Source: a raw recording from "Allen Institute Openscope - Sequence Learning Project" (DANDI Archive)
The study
Head-fixed mice on a running wheel passively watch three 2 s greyscale natural movie clips (A, B, C), while two-photon imaging covers four visual cortical areas at two depths each. The authors ask whether neurons come to predict a trained A-B-C sequence, and whether this is common to several areas.

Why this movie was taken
It is one of many recordings, not chosen for what it shows. It is from a session with clips and grey screen in random order, after 5 training sessions. Awake female mouse 703102, Cux2-CreERT2;Camk2a-tTA;Ai93, 148 days old; anteromedial visual cortex (AM), 167 µm deep, 29 min into the session. GCaMP6f in upper-layer excitatory neurons brightens when a cell fires. Left: fluorescence. Right: same field as dF/F against each pixel's median in this clip, 0% (black) to +36% (white); flickering speckle is noise. 142 frames, 0-59.32 s, about 0.42 s apart, each averaging 4 raw frames, smoothed; 1.21 µm pixels. Onsets every 2 s from -1.2 s: A C B C grey C B A B B C B C C C grey B A A C C grey A C grey C A C B A C. Running speed about zero (-1 to 1 cm/s). Single plane; brief events are blurred, and steady brightness is removed on the right.

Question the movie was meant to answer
Which cells change in fluorescence, when, and is there any relation to the clips or grey screen?

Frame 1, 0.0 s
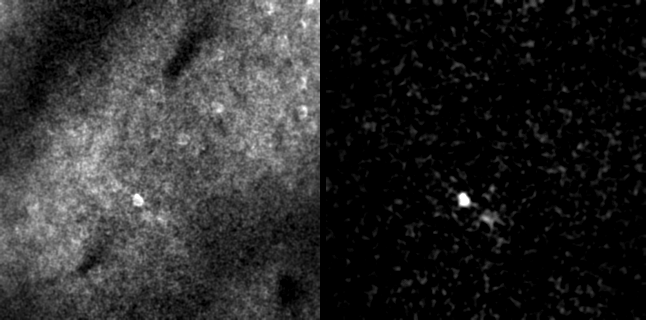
This is layer 2/3 of area AM, a higher visual area, in an awake mouse sitting almost still. The Cux2-driven excitatory neurons carry GCaMP6f: spikes open voltage-gated calcium channels, calcium binds the sensor, and fluorescence rises quickly and decays over several hundred milliseconds, so each frame reports recent spiking rather than single spikes. Scattered somata, some ring-like because the sensor is largely kept out of the nucleus, sit in a diffuse glow of labelled dendrites and axons. The elongated dark gaps are probably blood vessels or their shadows, which contain no sensor. These neurons combine input from V1, other cortical areas and thalamus; the experiment asks whether their firing follows the current clip or also carries expectation from the trained A-B-C order, here broken by random order.

Now, about 1.2 s into clip A, activity is sparse. One compact cell is far above its median, saturating the dF/F scale, so it has probably just fired a burst. A weaker, irregular patch beside it is also raised, perhaps its own dendrites, local neuropil or a neighbour slightly out of focus. Other visible somata, including bright ones near the field's edge, show little clear change, so their brightness is mostly baseline. One frame cannot tell a response to A from spontaneous firing; later A presentations will test that.

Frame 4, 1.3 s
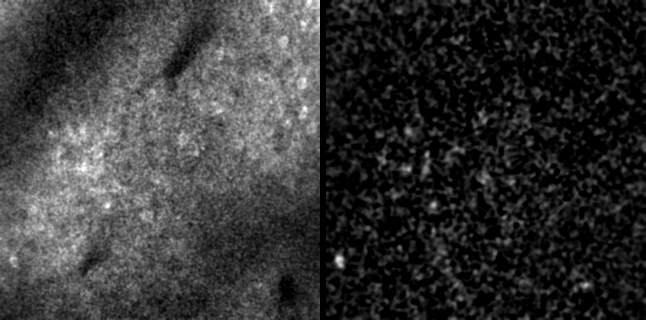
Activity passes between individual layer 2/3 neurons instead of rising in all of them together, as expected of sparse coding in this layer. In the last 0.8 s of clip A, the first cell's signal falls from 43% above its median to 8% within one frame step, and its neighbouring patch fades too. A fall to about a fifth in 0.42 s fits GCaMP6f clearing calcium after a burst that stopped abruptly; the field shifts by under 0.4 µm, so sideways movement does not explain it.

By 0.4 s, a second soma at the edge of the field has become active, still within A. It fades from 39% to 24% by 1.3 s, consistent with calcium clearing and the sensor unbinding. A smaller spot, a soma or process, lights up around C onset at 0.8 s and is weaker by 1.3 s.

Diffuse signal also rises by about 5% between 0.4 and 0.8 s. Labelled tissue gains about twice as much as the vessel shadows, so a uniform brightness offset is not enough; neuropil driven by the change to C is likely. One transition cannot establish clip selectivity.

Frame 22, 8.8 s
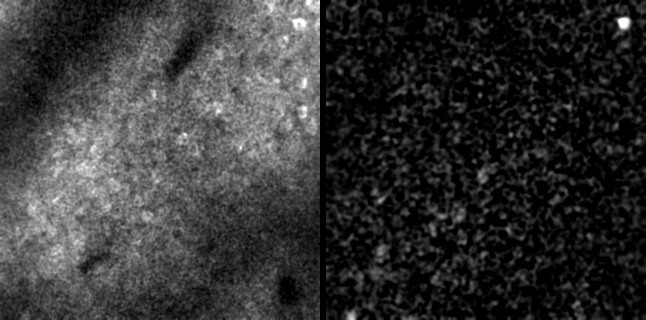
Layer 2/3 keeps signalling through brief bursts in changing small groups of cells, with no shared response to a clip. The edge soma brightens again to 30% in C at 2.1 s, so it fired anew, and then fades. As B begins, three separated somata rise, one of them in the cell-rich area (2.9 s); a vessel-side soma is modestly raised 1.0 s into B. At 4.6 s, 1.8 s into B, one soma in the cell-rich area saturates almost alone, and its calcium is still decaying as C returns. By 5.0 s a ring-shaped soma has joined it, too dark at 4.6 s to be a late-B cell, so this is probably a fast response to C. Late in C, a soma beside the elongated vessel is active at 6.3 s, then others at 6.7 s.

Grey does not silence the layer. A central soma saturates at 7.2 s, 0.4 s after the clip ends, and at 8.4 s, 1.6 s into grey, two somata at the edges of the field saturate; both are already dimmer by 8.8 s. Their firing therefore belongs to grey, spontaneous or perhaps anticipatory. The diffuse signal rises again early in B and in C, favouring clip-driven neuropil.

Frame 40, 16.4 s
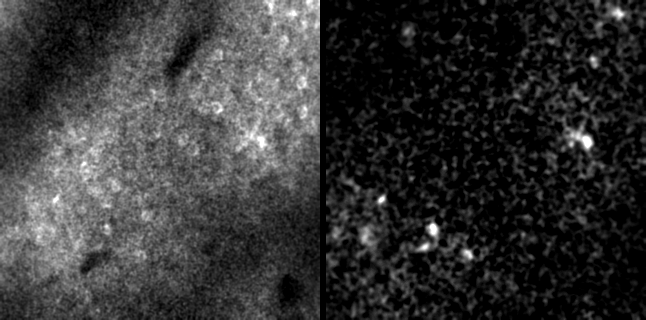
Clip B now shows a repeated order of firing in layer 2/3. A soma in the cell-rich area saturates at 10.9 s and again at 15.1 s, 0.1–0.3 s into B, and the same soma rose more weakly at the first B's onset at 2.9 s. The soma beside the elongated vessel raised 1.0 s into that first B follows it, 0.6 s into the second B and 0.8 s into the third. A third neuron saturates at 12.6 s, 1.8 s into B, exactly as at 4.6 s. Two of these Bs followed C and one A, so B's own imagery is a simpler drive than trained order. Each image pools about 0.4 s, so one labelled near an onset can already contain a fast response.

Another vessel-side soma, only about 20 µm from the mid-B cell, fires late in C at 10.5 s as it did at 6.3 s. In A, different cells take over: one at 13.0 s, a central one at 13.9 s and one beside the smaller vessel at 14.7 s. At 16.4 s, late in B, several scattered cells are raised together, probably partial co-recruitment, while most of the field stays near its median.

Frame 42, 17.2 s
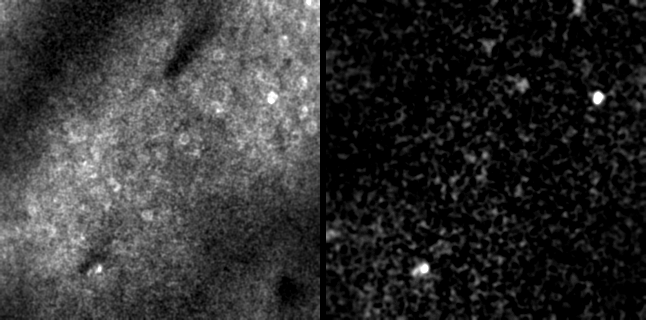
The B-to-B changeover repeats the firing order seen in earlier Bs. At 16.8 s, as the second B begins, most of the scattered late-B group has dimmed, but the ring-shaped soma in the cell-rich area now saturates. It is the neuron that fired at the end of both earlier Bs, so late-B imagery probably drives it. A vessel-side soma with an adjoining patch, not part of that pattern before, saturates too.

Beyond the ring-shaped cell, the early-B neuron is already at 36% and reaches 49% by 17.2 s, 0.4 s into the clip. It has now fired at the start of four Bs, after C, A and B, so it is probably responding to the clip's first images whatever came before; an image labelled at the onset still pools the following few tenths of a second. The late-B cell is near its median by 17.2 s, its drive gone, while the vessel-side cell dims more slowly. The field shifts by under 0.4 µm, so these unequal losses reflect calcium and firing rather than sideways movement.

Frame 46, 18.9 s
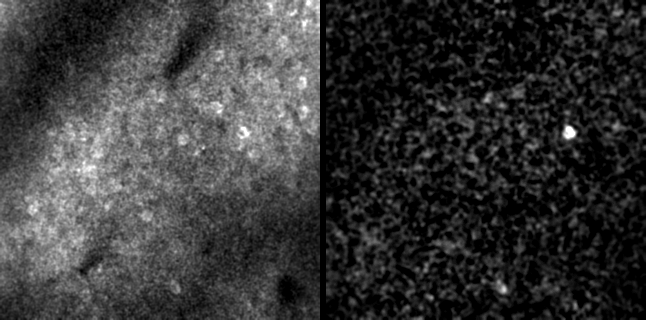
The second B drives the same neurons in the same order as the Bs before it. The early-B cell, saturated at 17.2 s, is near its median by 17.7 s, when the mid-B cell beside the elongated vessel is modestly raised, 0.9 s into the clip, its fourth B in a row. The other vessel-side cell fades in steps until 18.1 s, as expected when calcium clears and GCaMP6f unbinds.

At 18.5 s, 1.7 s into B, four separated somata are raised: one beside the vessel tip, a pair in the cell-rich area and one across the field. By 18.9 s most have dimmed, but one of the pair has intensified to saturation. It is the late-B cell, now active at the end of four Bs. C began only 0.1 s earlier, so its firing started in late B. Its companions differ from those at 16.4 s, so late B reliably recruits this one neuron within a changing group.

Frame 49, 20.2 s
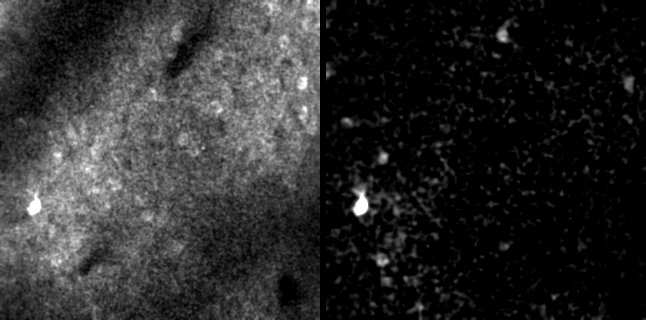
Clip C now recruits a sequence of small, separate groups, ending in an unusually strong burst. The late-B soma is back near its median by 19.4 s. At that time, 0.6 s into C, another soma in a cell-rich part of the field saturates, late enough for a visual response. Small spots and a patch beside it, probably neurites or neuropil, largely fade by 19.8 s. The soma stays saturated then, so firing probably continued, before dimming by 20.2 s. A vessel-side soma and one at the opposite margin rise at 19.8 s, then weaken, as does a soma near the round vessel that was also active 0.7 s into C at 5.5 s.

At 20.2 s, 1.4 s into C, one more soma goes from near median to strongly saturated within one frame step. Calcium also fills a tapering process, probably a proximal dendrite in the plane, as expected if a burst invades the dendrites. The same soma and process lit up 1.3 s into C at 10.1 s, so this neuron is probably driven by imagery at that point in the clip. The late-C cell beside the elongated vessel stays weak here, so its response is unreliable. The broader field darkens, so no general neuropil rise accompanies the burst.

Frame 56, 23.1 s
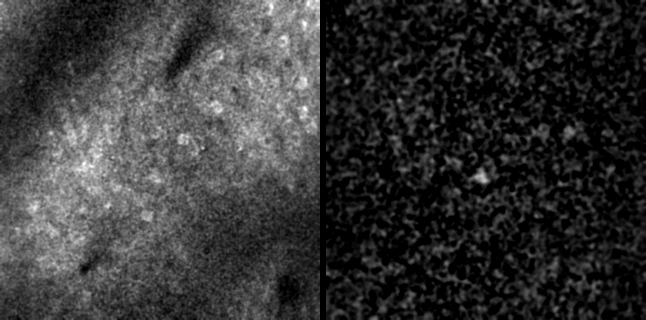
Clip B again plays out across the same three layer 2/3 neurons. The strongly active C neuron still saturates at 20.6 s, but its process has faded. Two somata at opposite margins are now saturated too, one beside an oblique streak that is probably neurite. At 21.0 s, 0.2 s into B, the C neuron is dimmer and the early-B cell saturates beside a similar streak; this is its fifth B onset in a row, so B's first images are a better explanation than firing left over from C.

The mid-B cell beside the elongated vessel follows at 21.5 s, 0.7 s into the clip, as the early-B cell dims, and is still modestly raised at 21.9 s. At 22.7 s, 1.9 s into B, the ring-shaped late-B cell saturates with almost nothing else active, then mostly fades by 23.1 s, when C has just begun and one central patch is modestly raised. The companions of earlier Bs are missing, yet the late-B cell fires for a fifth time, so the drive is specific to single neurons rather than to a group.

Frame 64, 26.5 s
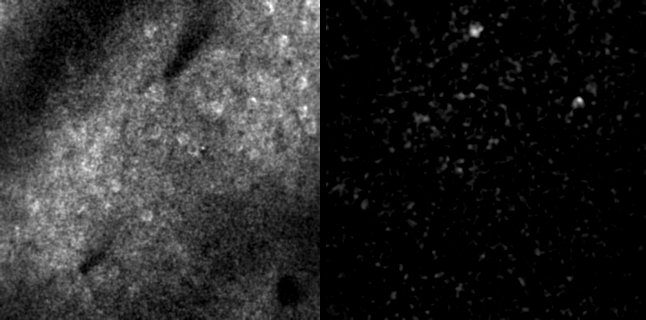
A vessel-side layer 2/3 neuron repeats its firing late in C, the clearest tie so far to imagery in this clip, though not on every trial. Early in the first C, at 23.6 s, two separated somata are modestly raised; both were active at 19.4–19.8 s, in the previous C, so they too may follow its imagery. At 24.4 s the vessel-side soma saturates, 1.6 s in. At 24.8 s, just as C restarts, it has faded and a neighbouring pair in the cell-rich area is bright. One of the pair was active at the end of C at 6.7 s, fitting late-C drive; the other is the early-B cell, here active without B. All are near median by 25.2 s.

One of the early-C somata returns at 25.7 s, 0.9 s into the second C. At 26.5 s, 1.7 s in, the vessel-side soma and its late-C partner are raised again, more weakly. The same vessel-side cell fired at this point at 6.3 and 10.5 s, but was weak in the C at 18.8 s: four clear responses in six Cs. Late-C imagery with unreliable gain explains this better than learned order or chance.

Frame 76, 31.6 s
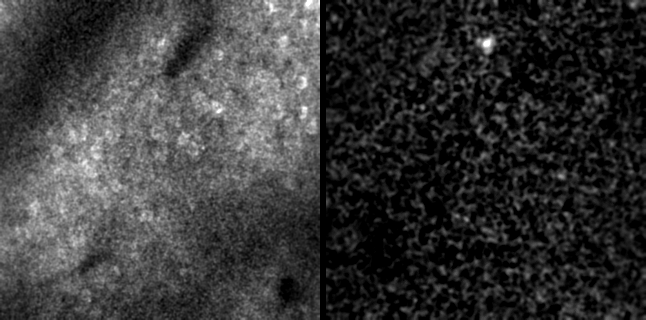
The late-C neuron fires in a third consecutive C, and its partner follows it each time. As that C starts, at 26.9 s, the partner and the early-B cell are bright again, as at the previous C-to-C change, and both fade by 27.3 s. At 28.2 s, 1.4 s in, the vessel-side soma saturates; by 28.6 s the partner is raised too. The cell fell silent between repeats and its response did not steadily adapt.

A central soma saturates at 29.0 s, 0.2 s into grey. The same cell saturated at 7.2 s, 0.4 s after another C gave way to grey, so it may respond to the clip's end or its removal. The field is near median at 29.9 s; at 30.7 s an edge soma rises, the one that saturated in the first grey.

B then starts its usual order: the early-B cell saturates at 31.1 s, 0.3 s in, after grey this time, and the mid-B cell follows at 31.6 s, about 20 µm from the late-C cell. The accompanying field-wide rise also came early in other Bs, so it is probably neuropil responding to the clip.

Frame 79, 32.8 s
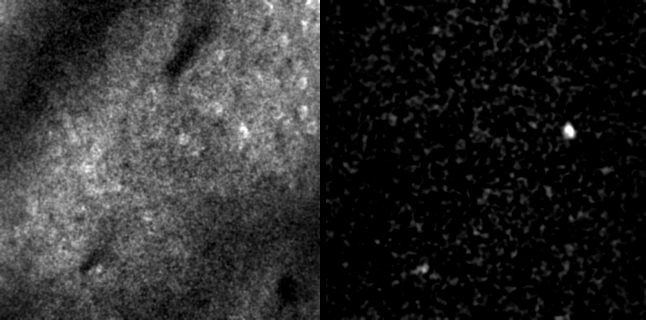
Late B drives the same layer 2/3 neuron for a sixth time. The mid-B soma that saturated at 31.6 s is only weakly raised 0.4 s later, so its firing was brief and the rest of B did not sustain it. At 32.4 s, 1.6 s into B, a small soma beside the vessel tip rises and then fades. It lies about 45 µm from the vessel-tip soma raised late in B at 18.5 s, so it is a different cell and not a repeat.

The late-B cell shows a faint patch at 32.4 s and saturates by 32.8 s, just as A begins. Its firing built up in late B, and it has done so at the end of every B so far, whether C, B or now A followed, so it does not depend on the next clip. A weak pair beside the smaller vessel is also raised. The diffuse rise seen at 31.6 s has gone by 32.4 s, so the neuropil signal belongs to the early part of B.

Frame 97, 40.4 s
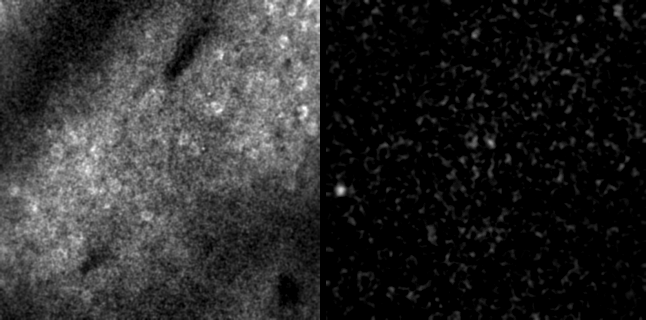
Clip A turns out to have its own order of layer 2/3 firing. At 33.2 s, 0.4 s into A, a soma at the edge of the cell-rich area saturates, the cell that did so at 13.0 s early in the previous A. At 34.1 s, 1.3 s in, two neighbouring somata fire, the same pair that was active at 0 s, 1.2 s into A. At 34.5 s, 1.7 s in, the soma beside the smaller vessel saturates, as at 14.7 s. In the next A the early cell returns weakly at 35.3 s, when a soma toward the large vessel saturates; the mid-A pair stays silent, and the smaller-vessel cell fires again at 36.6 s. So some A responses are near certain and others come and go.

The two Cs are sparser. A marginal soma and a nearby streak, probably neurite, rise at 37.9 s, and the late-C partner fires at 38.7 s, 1.9 s in. In the second C the soma near the round vessel responds at 39.5 s and a marginal soma is bright at 40.4 s, 1.6 s in. The vessel-side late-C cell stays below 10% in both, which shows unreliable gain rather than absent tuning.

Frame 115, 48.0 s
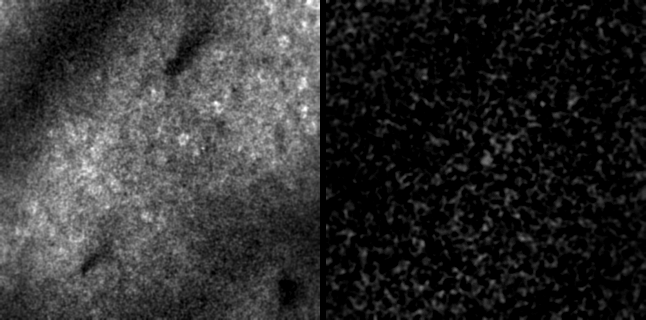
Layer 2/3 stays sparse through two grey periods and the A and C between them, but the clip-linked cells keep their places. In the first grey, an edge soma is raised at 41.2 s, the cell also active in both earlier greys though at different delays, and another soma saturates at 42.5 s, 1.7 s in. Firing without a clip may be spontaneous or anticipatory; the shifting delays favour spontaneous.

A then recruits its early pair weakly at 43.3 s, 0.5 s in. The mid-A soma active at 0 and 34.1 s shows only a faint rise at 44.2 s, but the smaller-vessel cell saturates at 44.6 s, 1.8 s in, for the fifth A in a row. In C, a soma in a cell-rich area is active at 45.4 s, about 35 µm from the one that fired at this point at 19.4 s, so it is no repeat. The neuron with the dendrite-filling burst at 20.2 s is weakly raised at 46.3 s, and the late-C partner fires at 46.7 s without its vessel-side companion. By 48.0 s in grey, only a faint central patch remains. A quiet cell may still have fired: in this mouse line only about 40% of single spikes were detected even in close-up imaging [PMC8060029].

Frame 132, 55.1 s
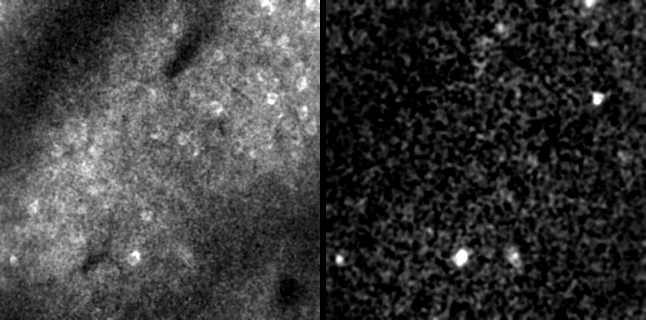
Layer 2/3 again gives each clip its own timed responses, with several cells recovering after weak trials. At the change from grey to C at 48.8 s, several cells and a thin process in the cell-rich area light up together. The soma near the round vessel follows at 49.6 s, and at 50.5 s, 1.7 s in, the late-C cell saturates beside the elongated vessel; its partner is raised as the clip ends.

In A, a soma toward the large vessel saturates at 51.3 s, about 35 µm from the one at 35.3 s and so a different cell, while the usual early-A cell is only weak. The mid-A soma from 0 s rises at 51.7 s and saturates at 52.2 s, 1.4 s in; the smaller-vessel cell follows at 52.6 s, 1.8 s in, its sixth A. The order early, middle, late is thus carried by the same neurons, with variable strength.

C brings a weak central ring-shaped soma at 53.9 s, then at 54.3 s, 1.5 s in, the late-C cell and the neuron that filled its dendrite at 20.2 s are active together. A soma rises in the last moments of C at 54.7 s and brightens at 55.1 s, when B has begun and the early-B cell saturates among several others, as at every earlier B.

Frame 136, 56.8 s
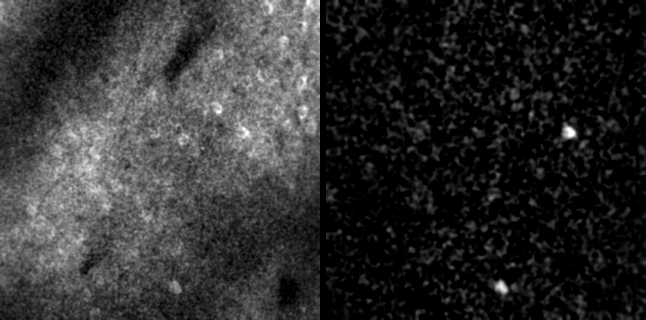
The last full B runs through its established order in layer 2/3. By 55.5 s, 0.7 s in, the early group is back near median, the early-B cell included, as after every B onset; that brevity is its normal response to the clip's first images. The mid-B soma beside the elongated vessel is modestly raised at 55.5 s and brighter at 56.0 s, so its firing grew within B. It is the cell that fired at 31.6 s and in all the earlier Bs, 0.4 to 1.2 s after onset. Two other cells are raised with it, and all fade by 56.4 s.

At 56.8 s, just as A begins, the late-B cell is bright again, for the seventh B out of seven, along with a soma far from it that was also active just after B ended at 18.9 s. This is too early for a response to A, and earlier Bs ended the same way before C, B or A, so late-B imagery explains it better than anticipation of the next clip. The diffuse signal is high through the first 1.2 s of B and has fallen by its end, as in other Bs.

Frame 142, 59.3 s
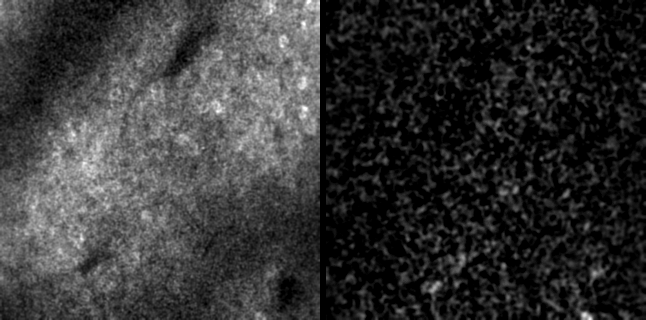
Clip A ends the movie with its early, middle and late neurons in order once more. By 57.2 s both cells from the B-to-A change are near their medians. The early-A soma at the edge of the cell-rich area is active 0.4 s in, as after every A onset seen here, with a weak patch toward the large vessel, where a soma was active about 0.5 s into the As at 34.8 and 42.8 s. Little remains at 57.6 s. The mid-A soma is modestly raised at 58.1 s, 1.3 s in.

At 58.5 s, 1.7 s into A, the soma beside the smaller vessel saturates, with two more near the round vessel. It has now fired late in all seven As, after C, B, A or grey, so late-A imagery is its likely drive. One of the round-vessel pair fades first; the other and the smaller-vessel cell persist as C begins, probably as residual calcium. By 59.3 s a margin soma is active 0.5 s into C, and the diffuse signal is up again as at other C onsets, probably neuropil. Overall, firing is sparse but clip tuning is strong and well timed; the order within a clip follows its imagery, and no expectation of the next clip is needed to explain it.

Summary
Layer 2/3 excitatory neurons in AM combine visual and other cortical inputs, and a cell's spikes admit calcium that GCaMP6f reports for several hundred milliseconds. This population signalled sparsely: brief bursts in single cells or small groups while most of the field stayed near its median. The bursts were nevertheless ordered by the clips. In every B, one soma fired within about 0.6 s of onset, one beside the elongated vessel followed at about 0.4–1.2 s, and a third fired at the very end (for example 10.9, 11.4 and 12.6 s). A soma beside the smaller vessel fired late in every A, and another early in every A whose onset was filmed. C recruited its cells less reliably. Grey was quiet but not silent. Diffuse signal rose early in B and C and stayed low through most of A; it grew with tissue brightness, so it is probably clip-driven neuropil rather than a uniform offset. In V1, neuropil responses are likewise more reliable than those of nearby somata [PMC5519560].

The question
Yes for the clips. The early, middle and late B neurons each responded in 7 of 7 Bs, the late-A neuron in 7 of 7 As (weakest at 0.4 s) and the early-A neuron in 6 of 6; apart from the early-B cell, none did so at the same phase of another stimulus. The vessel-side late-C neuron fired in 7 of 12 full Cs (6.3, 10.5, 24.4, 26.5, 28.2, 50.5 and 54.3 s). About fifteen of some 45 active cells were tied to clip and time. The combined pattern of active cells identifies the stimulus correctly in all 29 complete presentations, against 26% with shuffled labels. This resembles the sparse, well-timed episodes with variable gain seen in V1 during natural movies [PMC8397750]. For grey the relation is weak: an edge cell was active in three of four periods (8.4, 30.7 and 41.2 s) at different delays. The main responses came whatever clip preceded or followed. No intact A-B-C occurs, and no matched trained-order recording of these cells is available, so sequence expectation is not tested.

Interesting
1. A central soma saturated just after C gave way to grey at 7.2 and 29.0 s, but not at 41.2 or 47.1 s. It could respond to the clip's end or its removal, or fire by chance; my confidence is low. Other work reports raised V1 activity when an expected image is omitted [PMC10849505]. Grey after each of the three clips, many times, would separate these.

2. The late-C neuron reached 52% in one C and under 10% in others, while neurons tuned to A and B rarely failed. I am confident of the tuning and unsure why its gain varies. One soma near the round vessel responded at about 20% in all three Cs that followed B (5.5, 19.8 and 23.6 s) but in only some others; three trials are too few to call this learned order. Many Cs after each predecessor, with pupil size recorded, would test both.

3. At 10.1 and 20.2 s the same neuron's burst filled a tapering process, which faded one frame step later while the soma stayed bright. The field did not shift sideways, and the repeat argues against chance movement in depth. Faster clearance from a dendrite's higher surface-to-volume ratio is plausible, with moderate confidence. Fast volumetric imaging with a calcium-insensitive marker would decide.

